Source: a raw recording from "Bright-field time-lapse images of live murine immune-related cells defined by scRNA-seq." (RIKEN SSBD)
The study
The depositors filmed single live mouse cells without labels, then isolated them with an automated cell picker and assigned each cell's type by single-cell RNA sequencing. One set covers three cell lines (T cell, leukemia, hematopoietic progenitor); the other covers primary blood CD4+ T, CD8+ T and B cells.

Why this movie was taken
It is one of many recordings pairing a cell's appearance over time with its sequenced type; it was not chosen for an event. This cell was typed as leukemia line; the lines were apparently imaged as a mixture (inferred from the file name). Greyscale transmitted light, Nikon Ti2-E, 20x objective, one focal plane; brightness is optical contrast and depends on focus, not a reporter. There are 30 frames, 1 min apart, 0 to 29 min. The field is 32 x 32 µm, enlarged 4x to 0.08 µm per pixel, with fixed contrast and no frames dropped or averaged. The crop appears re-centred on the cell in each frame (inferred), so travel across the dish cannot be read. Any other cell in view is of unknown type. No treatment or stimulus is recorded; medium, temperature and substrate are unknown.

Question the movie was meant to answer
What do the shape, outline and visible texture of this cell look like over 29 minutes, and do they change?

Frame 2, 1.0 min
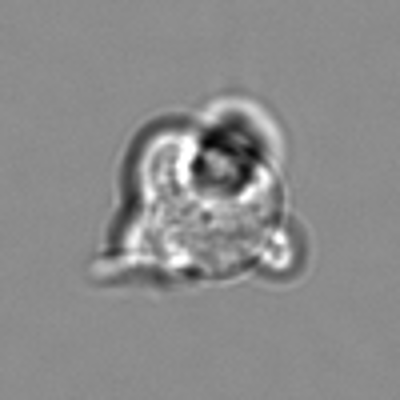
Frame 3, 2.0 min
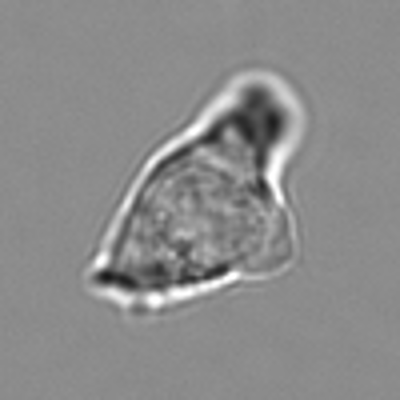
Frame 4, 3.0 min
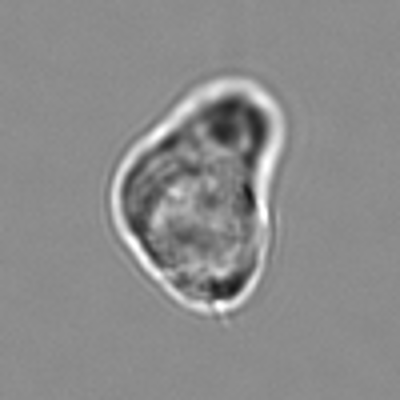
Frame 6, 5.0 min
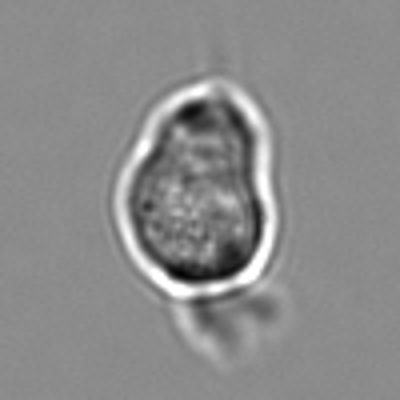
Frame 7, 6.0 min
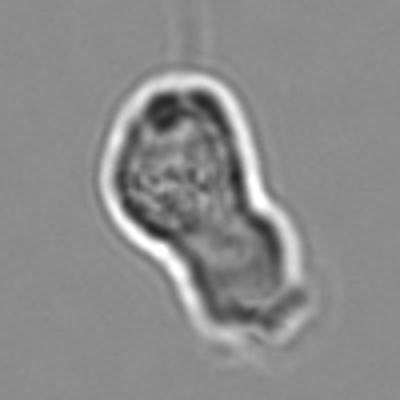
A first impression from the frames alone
Long paired streak that holds its direction while the cell changes shape and turns, suggesting a leash or attached filament. Seen: the streak is faint at 1-3 min, strong at 6-12 min, weak at 13-14 and 19 min, visible again at 20-23 min and faint at 24-26 min. It ends at the cell, never emerges on the far side, and follows the rear compartment sideways when the cell stretches at 22-24 min. Inference: an out-of-focus membrane tether, retraction fibre or external filament longer than the visible field. If it is a tether and fluid drifts, the cell could be hanging from it, which would explain both a constant direction and a body free to turn. A substrate scratch, or a residue of background processing, is less easy to reconcile with the cell-following position but is not excluded.

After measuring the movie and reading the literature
Faint thread ends at a crawling leukaemia cell
In one movie of one mouse leukaemia cell, a thin out-of-focus thread ended at one side of the cell and never appeared on the opposite side, which fits a strand of membrane trailing behind a crawling cell, although its material and far end were not seen.

What cannot be settled comes first: there is no membrane label, z-stack or uncropped field, so the material and far end of this thread are untested, and a change in its direction, which would have pointed to a distant anchor, did not survive a time-aware test (p 0.21). The evidence is one cell, with one weak second case.

A mouse leukaemia cell rounds up, then puts out broad protrusions again. From about 6 min a dark line with bright flanks runs from its upper pole to the edge of the field. It is detected in 17 of 30 frames, against 0 of 60 frames of two rounded cells. It is marginal before frame 7 and doubtful after frame 27. The strongest result needs no assumption about the stage: in 22 of 22 testable frames nothing continues on the far side of the cell. The line ends at the cell, so it is neither a through-going scratch nor a camera stripe.

The depositors' crop follows the cell, but the background mottling lets the lost travel be recovered. The mottling is probably locked to the camera, so this is travel relative to the camera. On that scale the cell moved about 25 um directly away from the line and then about 18 um to the right, while the cell end of the line advanced about 29 um. The line crosses area bare in 3 of 3 early frames and present in 5 of 5 late ones; an artificial line there is recovered. Stage drift could imitate this, but a rounded cell on another plate stayed within 3 x 6 pixels, against 75 x 46 here.

By inference, the likeliest identity is a membrane tether or retraction fibre drawn from the rear (about 60%). A protrusion at its base in one frame and short rear lines in another motile leukaemia cell (7 of 30 frames by eye, only 2 by detector) agree, weakly. The main rival, a fibre caught on the cell, stays at about 25%: another leukaemia cell in this dataset holds a thick rod. The first reader's leash in drifting fluid is not needed, because the cell is protrusive and changes course, but it was not tested.

The record is silent and no linked paper was found. The nearest paper opened describes retraction fibres floating free behind randomly migrating Dictyostelium; leukocyte tethers under flow are also established. What remains new is only a label-free instance in a leukaemia cell, together with the practical point that these re-centred crops still contain recoverable tracks in camera coordinates. Uncropped frames and a membrane dye would decide it.

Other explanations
External fibre caught on the cell, slack, sliding or dragged (about 25%). For: 1 of 4 leukaemia movies (plate12_89) shows a cell bound to a swinging rod, so fibres do occur in this dataset. Against: that rod is thick, in focus and projects past the cell; here 0 of 22 frames show anything past the cell. A dragged thread is not excluded.
Trail deposited on the dish (about 8%). Against: about 5 um sideways shift at one height, which stage drift could mimic.
Scratch or pre-existing line (about 4%). Against: a through-going line would emerge on the other side, 0 of 22; the early strip is bare (assuming a stable stage). A line that always happened to end under the cell while the stage drifted with it is not strictly excluded.
Camera stripe or background-processing residue (about 3%). Against: the streak moves independently of the camera-locked mottling, ends at one side of the cell only and is absent in 60 of 60 rounded-cell frames. Cropping and bicubic enlargement cannot make a one-sided line; no frames were averaged. Re-centring can create apparent constancy of position but not the streak.

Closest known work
Nearest opened: PMC12887596 (passages read). Randomly migrating Dictyostelium draw retraction fibres that were harder to image because they could float away from the glass. Same: amoeboid cell, no imposed flow, fibre not stuck down. Differs: organism, fluorescent label. What is left as new here: only the instance, in a mouse leukaemia line, label-free.
PMC8230032 (passages read): neutrophils rolling under flow pull tethers about 20 um long that can break and leave pieces. Differs: shear-driven.
PMC11473597 (passages read): review of retraction fibres and migrasomes, including in immune and cancer cells, with beads on fibres. Differs: no trailing tether of a leukaemia line in bright field in the passages read.
PMC4928115 (abstract only): rolling mouse neutrophils form load-bearing tethers 2-30 um long. Differs: labelled cells, high shear.
PMC9763939 (abstract only): amoeboid migration of B-leukaemia lines in confinement; the abstract mentions no trailing tether.

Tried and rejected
Withdrawn: the pivot and lever-arm argument. A common pivot fitted little better than constant tilt (2.1 against 2.6 deg rms), the Spearman test (p 0.016) ignored time order, and the circular shift gives p 0.21.
Withdrawn: treating the background-based coordinates as dish coordinates. They are probably camera coordinates. Matching backgrounds across movies gave no decisive peak (10 of 10 pairs ambiguous, best 0.48 against 0.44), so this neither confirms nor refutes it.
Measurements against or not helping: frame 29 gives no streak (-0.19); frames 2-6 are near the null; streak and cell sideways steps do not correlate (r 0.19, p 0.47), so no lock-step coupling is shown; averaged vertical-column profiles showed no clear late streak, because averaging smears a tilted, moving line; the line fit of a check picked a flank at frame 6; the high-gain view saturated; the direction search missed frame 10; other7 registration mostly failed.

